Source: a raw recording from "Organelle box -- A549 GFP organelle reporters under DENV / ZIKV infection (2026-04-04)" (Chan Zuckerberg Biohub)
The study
Live A549 human lung adenocarcinoma cells, each well carrying one GFP-tagged organelle marker, were imaged in 3D on a spinning-disk confocal under three conditions, uninfected, dengue virus or Zika virus. For this marker there is one well per condition.

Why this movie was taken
It is one of 9 fields from dengue well A5, part of a systematic collection following organelle markers during infection; it was not chosen for what it shows and may be uneventful. Left panel: GFP-tagged PNPLA2, a marker for lipid droplets, as the archive's maximum projection, which may not span the whole cell depth; gamma 0.7, fixed contrast, brightest parts can saturate. Right panel: label-free phase of the same field, one plane. 0.352 µm per pixel. Five frames, at 0, 6, 12, 18 and 24 h after the first frame; filming began an unspecified few hours after virus was added, and the dose is not given. No channel reports which cells are infected. Cells can move, divide or detach unseen between frames. No correction for bleaching, drift or focus was added. Fields of one well may overlap and are not independent replicates.

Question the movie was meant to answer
In a well given dengue virus, do the PNPLA2 signal and the cells' number, shape or texture change over 24 h, and if so, in which cells and when?

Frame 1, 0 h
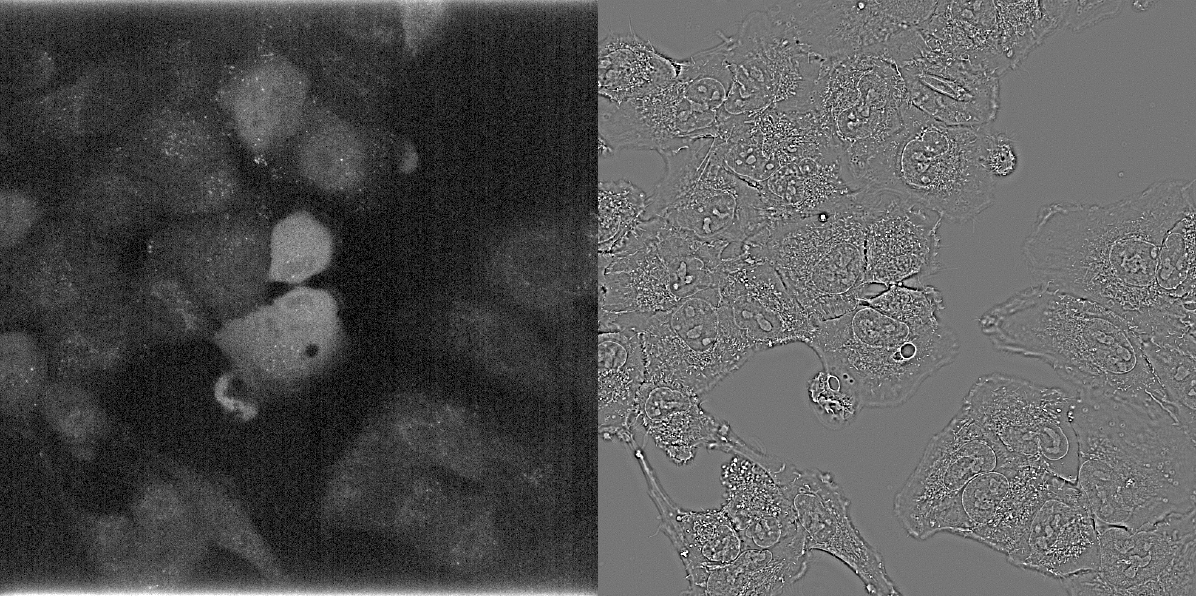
The A549 cells form a partly confluent epithelial sheet whose lipid droplets store neutral fat, and PNPLA2 (ATGL) is the lipase that starts releasing it. The enzyme cuts the first fatty acid from triacylglycerol; it moves between cytosol, ER and droplet surfaces, with ABHD5 activating it and G0S2 restraining it. In other work, dengue virus replicates on remodelled ER, its capsid protein binds droplets [PMC2760139], and infection drives lipophagy that feeds fatty acids to β-oxidation [PMC3185800]. The experiment therefore asks whether PNPLA2 is redistributed or changes in amount, and whether cells sicken.

At this first time point most cells look healthy: they lie flat in islands around open space that takes up about a quarter of the field. The sheet is already proliferating: one flat cell near the upper island edge has no nuclear outline but a dense bar across its middle, most likely a metaphase plate seen edge-on. PNPLA2 is mainly diffuse, with fine puncta in some cells that probably mark small droplets and faint crescents beside some nuclei, so much of the tagged pool appears to be off droplets. Its level varies widely; two neighbouring bodies at an island edge far outshine the rest, probably from uneven expression. The larger shows two nuclear shadows, so it may be two cells, and holds a round compartment about 5 µm across that excludes PNPLA2 and matches a ring-bordered vacuole in phase. Beside it, a small rounded body with curved PNPLA2 signal is probably a dying cell or fragment. Since hours have already passed since virus addition, this is not a pre-infection baseline, and neither brightness nor the vacuole identifies infection.

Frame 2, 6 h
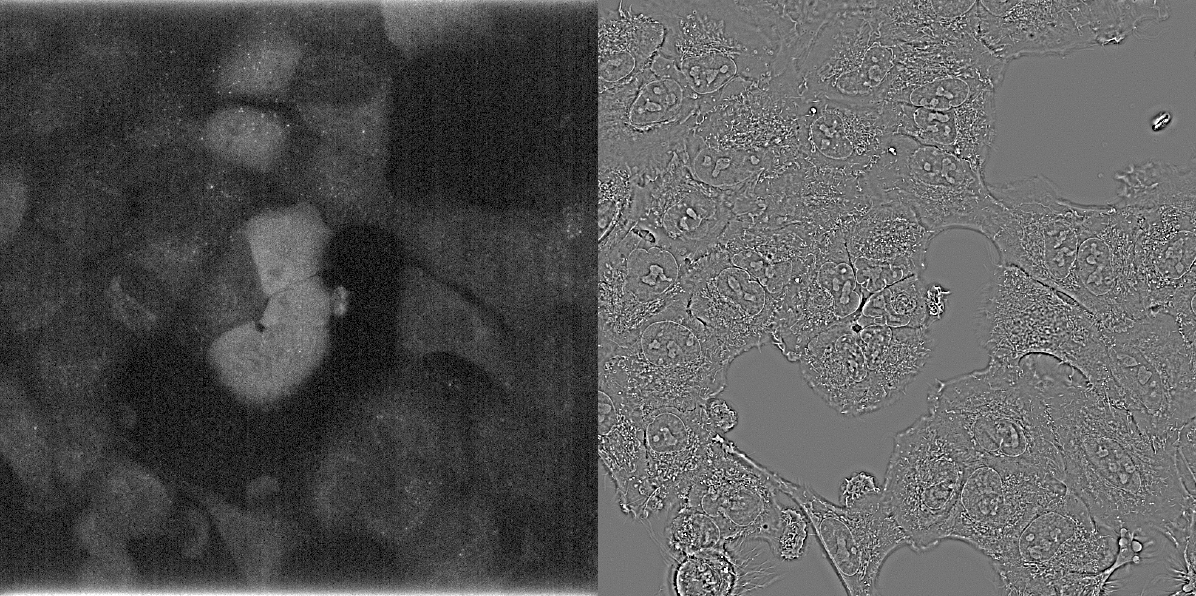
The A549 sheet is behaving like a growing epithelium, and division is now evident: where a cell held a metaphase-like plate at 0 h, two nuclei of similar size lie side by side, as expected of daughters. Cells on facing island edges have also advanced and now touch, splitting the open space into separate gaps that cover about a sixth of the field. Spreading, probably lamellipodial, and division together explain this, and they argue against widespread cytopathic damage so far. At the lower margin, one cell has rounded up, trailing radial retraction fibres; that suits mitotic rounding, though early detachment could look similar. Several small, granular rounded bodies at gap edges are probably dying cells or fragments, so some loss accompanies the growth.

The strongly PNPLA2-positive group is pressed together and now has at least three territories, with four nuclei in phase: one in the upper cell, one in the middle and two in the lowest part. Since the larger body may already have been two cells, this allows a division since 0 h but does not prove it. Their signal is still mainly diffuse, elsewhere fine puncta remain scattered, and there is no clear shift of the lipase onto droplets. The large round vacuole is no longer evident; it may have emptied, shrunk or moved, and the small PNPLA2-free notch at the cell border could instead be a gap between cells. None of this shows which cells carry dengue.

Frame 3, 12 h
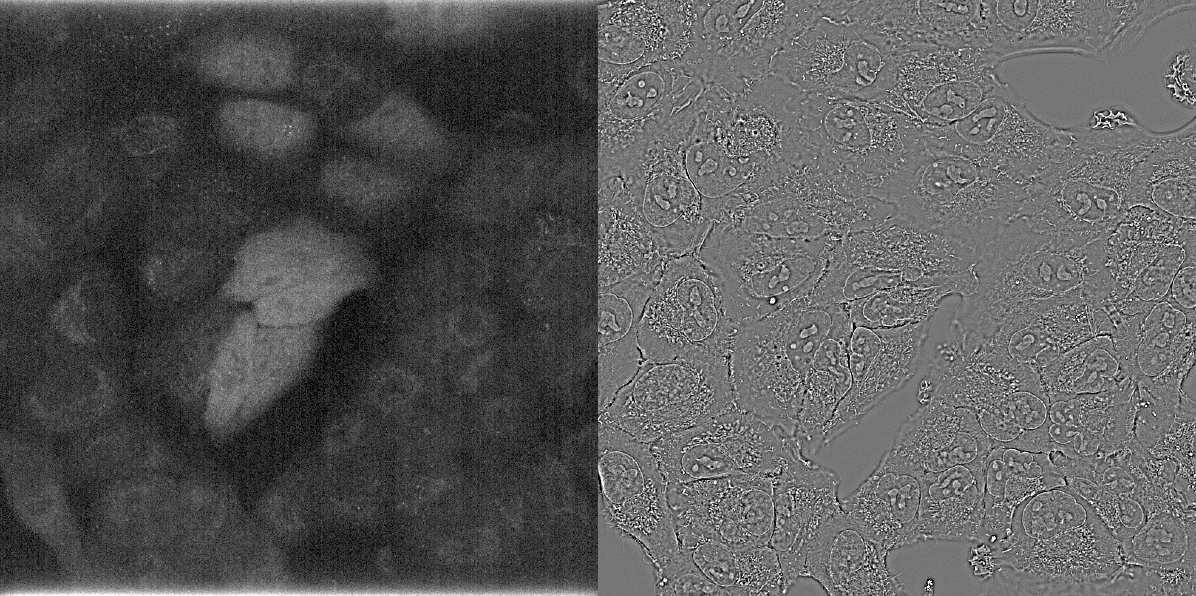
The A549 sheet keeps closing its gaps: cells have spread and packed into the central opening, leaving a tapering slit, and open space is down to about 6% of the field. Most cells remain flat with clear nucleoli. The rounded cell at the lower margin is gone and flat cells occupy its place, which fits completed mitosis, though detachment unseen between frames remains possible. Widespread cytopathic damage is still not visible.

The strongly PNPLA2-positive group still holds four nuclei, as at 6 h, but its cell borders are now clearer because the cells have flattened; no new division is needed to explain them. Together they cover about 2,000 µm², against 1,250 µm² at 0 h, while their mean signal is only a little over a tenth lower. That fits the same or a growing pool of lipase spread through wider cells better than bleaching or loss. The signal stays diffuse.

In the packed area beside the slit, many nuclei are notched or lobed around a patch of granular cytoplasm. Weakly labelled cells show PNPLA2 rings or crescents over such juxtanuclear patches, possibly an ER-associated or clustered droplet pool. Similar crescents were present in fewer cells at 0 and 6 h, so the pattern has become clearer rather than newly appeared; it does not identify dengue-infected cells.

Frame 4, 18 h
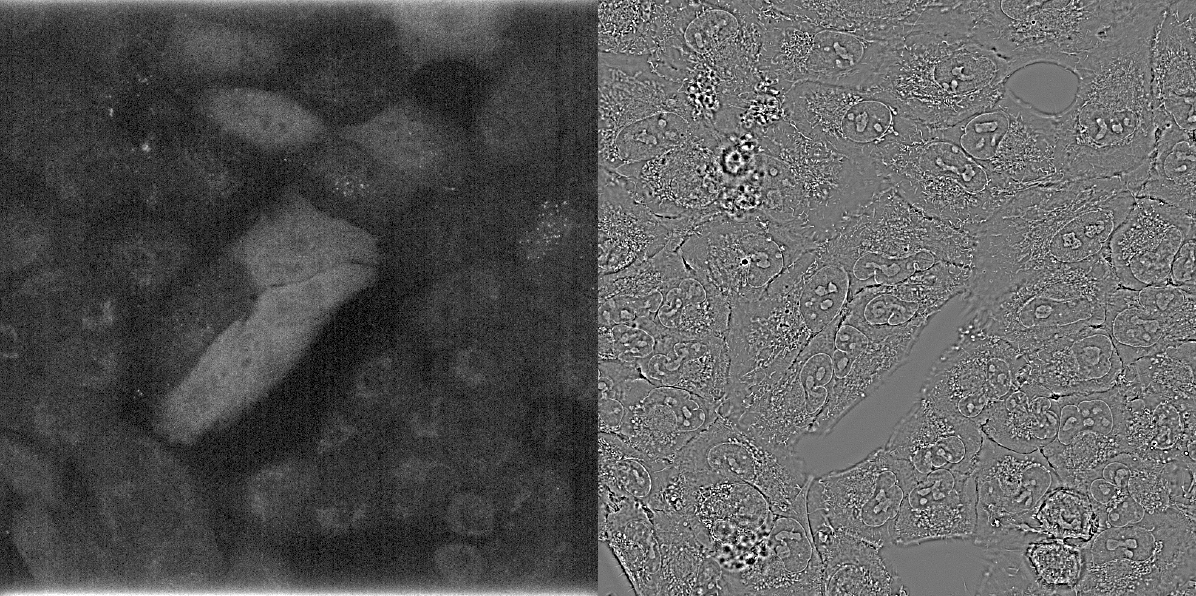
The A549 sheet keeps growing: the opening near the upper edge has shrunk to a small oval hole, and the strongly PNPLA2-positive cells have stretched along the remaining slit, consistent with spreading and crowding. Their elongated lower profile contains three nuclei, two of them bilobed; the border seen inside it at 12 h is now only a faint notch, more likely because the cells overlap than because they have fused. Two compact rounded cells now sit side by side near the lower margin, where a large flat cell lay at 12 h. They are probably daughters just after division, but two dying cells could look similar.

New clusters of dense, round granules appear in phase over the upper-left and lower-left cells. They may be cell fragments settled on or engulfed by neighbours, or vacuoles in stressed cells; either way, damage is local. A few bright PNPLA2 puncta lie over the upper cluster, with no clear match at the lower one.

Elsewhere, two weakly labelled cells show denser groups of puncta, perhaps lipase on clustered droplets, though one had puncta earlier. In the crowded cells, compact PNPLA2 crescents again sit in the clefts of lobed nuclei. Their persistence over two frames makes a chance focus change less likely. Most signal remains diffuse, and none of these changes establishes a dengue effect.

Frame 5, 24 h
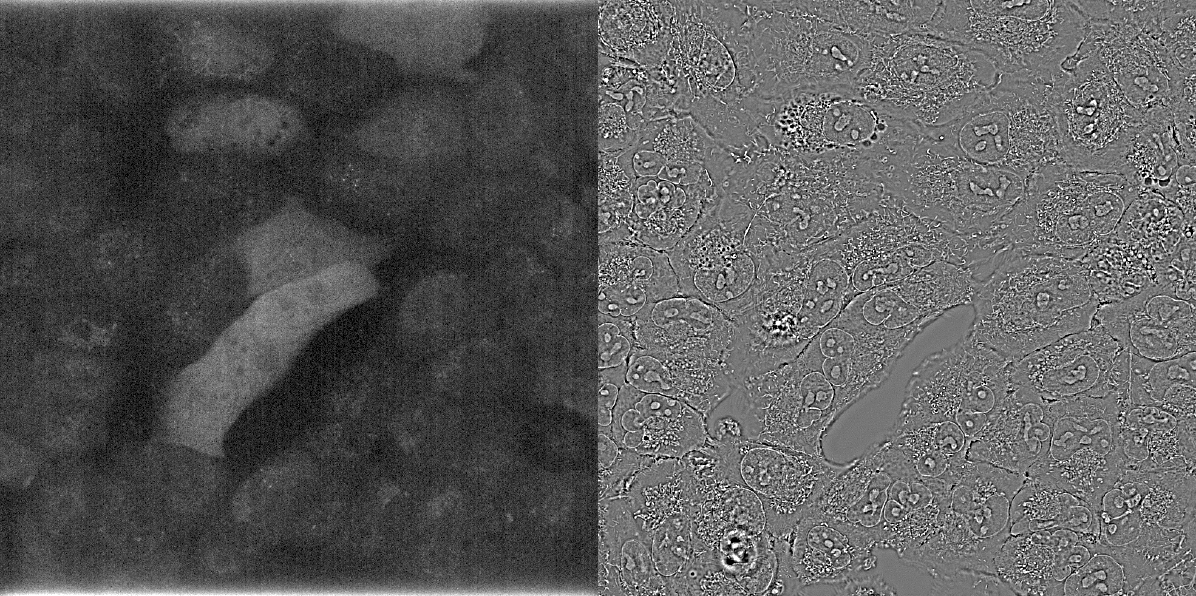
The A549 sheet is nearly confluent, with open space down to 1-2% of the field: the oval hole near the upper edge has closed, and the central slit is shorter. The paired rounded cells at the lower margin are gone and flat cells lie there, which fits daughters respreading after mitosis, though detachment remains possible. Lobed or clustered nuclear profiles, wrapped around juxtanuclear granular cytoplasm, are now common across the field. Uninfected crowded fields show them too, so they are no sign of infection.

The granule clusters have changed. The upper-left ones have largely dispersed along with their PNPLA2 puncta, favouring surface debris over lasting damage. At the lower left, a compact ring-bordered body holds dense material, probably an engulfed fragment, and a new dense cluster lies beside the strongly positive group. A moderately PNPLA2-positive cell near the top, which lacked such structures at 18 h, now contains dense round bodies about 1-2 µm across around its nucleus. Some match holes in its diffuse signal: vacuoles or large droplets without obvious lipase rims. A weakly labelled cell at the right edge holds similar dense bodies, and two cells just below it have become coarsely granular, including the one whose PNPLA2 puncta have faded since 18 h.

The strongly positive cells remain diffuse, the upper one dimmer than the lower, much as at 18 h. Over 24 h, the movie shows growth, then late vacuolation and coarse granularity in a few cells, but no sustained PNPLA2 relocation onto droplets or widespread cytopathic damage. Without an infection marker, none of this can be assigned to dengue.

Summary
A549 cells store triacylglycerol in lipid droplets, and PNPLA2 (ATGL) starts its breakdown when it is active on the droplet surface. At 0 h, islands of mostly healthy, spread cells held tagged lipase largely in a diffuse pool, with fine puncta in some cells and faint juxtanuclear crescents in others; levels differed greatly between cells. Open space fell from about a quarter of the field at 0 h to about 6% at 12 h and 1-2% at 24 h, through spreading plus division. A metaphase-like plate at 0 h was followed by paired nuclei at 6 h. Rounding at the lower margin at 6 h and a rounded pair there at 18 h were each followed by flat cells, suggesting but not proving further mitoses.

The strongly positive group already had four nuclei at 6 h and kept four to 24 h. It spread from about 1,250 to 2,300 µm² and stretched along the slit, its signal diffuse and only modestly dimmer. Weak cells showed juxtanuclear rings and crescents that became clearer from 12 h, and two showed denser puncta at 18 h, fading in at least one. Granular debris appeared at 18 h and had partly cleared by 24 h, when a few cells had become vacuolated or coarsely granular.

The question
The movie answers this partly. Cells fill space and pack more closely, and widespread cytopathic damage is not visible. Three uninfected fields viewed for comparison also close their gaps and show lobed nuclei; debris clusters and juxtanuclear PNPLA2 rings occur in uninfected cells too. None of these is therefore evidence of dengue. There is no sustained, field-wide move onto droplets: bright puncta are scarcer at 24 h than at 0 h, as in the uninfected fields. The strongest signal dims as its cells spread, and the group's total does not fall, so dilution by spreading fits better than loss or bleaching.

The best candidate for a virus effect is late vacuolation. At 24 h, two cells here carry dense round bodies around the nucleus, and vacuolated cells also appear in another dengue field and in a Zika field; I did not see comparable cells in the three uninfected fields at 24 h. With one well per condition, few cells, no pre-infection frame and no infection marker, this is a lead and not a demonstrated dengue effect.

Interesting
1. The dense bodies in the upper PNPLA2-positive cell, about 1-2 µm across, were absent at 18 h and partly match holes in its signal at 24 h. They could be vacuoles, lysosomes, or large droplets that the lipase does not coat. I am fairly sure of the exclusion, unsure of the identity. Neutral-lipid dye, LAMP1 and dengue NS3 or E staining, with the fraction of vacuolated cells counted in replicate wells, would separate these and test the link to infection.

2. As the sheet crowds, nuclei look notched or multilobed, with granular cytoplasm and a PNPLA2 crescent in the cleft. Flaviviruses concentrate ER beside the nucleus [PMC10754076], so this could be mistaken for a replication compartment, but uninfected fields show lobed nuclei and juxtanuclear PNPLA2 too. Crowding is the simpler explanation, with moderate confidence. An ER marker with double-stranded RNA staining, at matched cell density, would decide.

3. The elongated strongly positive profile holds three nuclei with no clear internal border at 24 h. Borders were visible at 12 h, so failed cytokinesis is unlikely; overlapping cells are more likely than fusion, with low confidence. A membrane label imaged every 10 minutes would tell.

4. The lower-left granule cluster at 18 h is followed by a ring-bordered body at 24 h, perhaps a neighbour engulfing a dead cell. Confidence is moderate to low. A pH-sensitive corpse label with membrane imaging could test engulfment; viral staining could ask whether the corpse was infected.

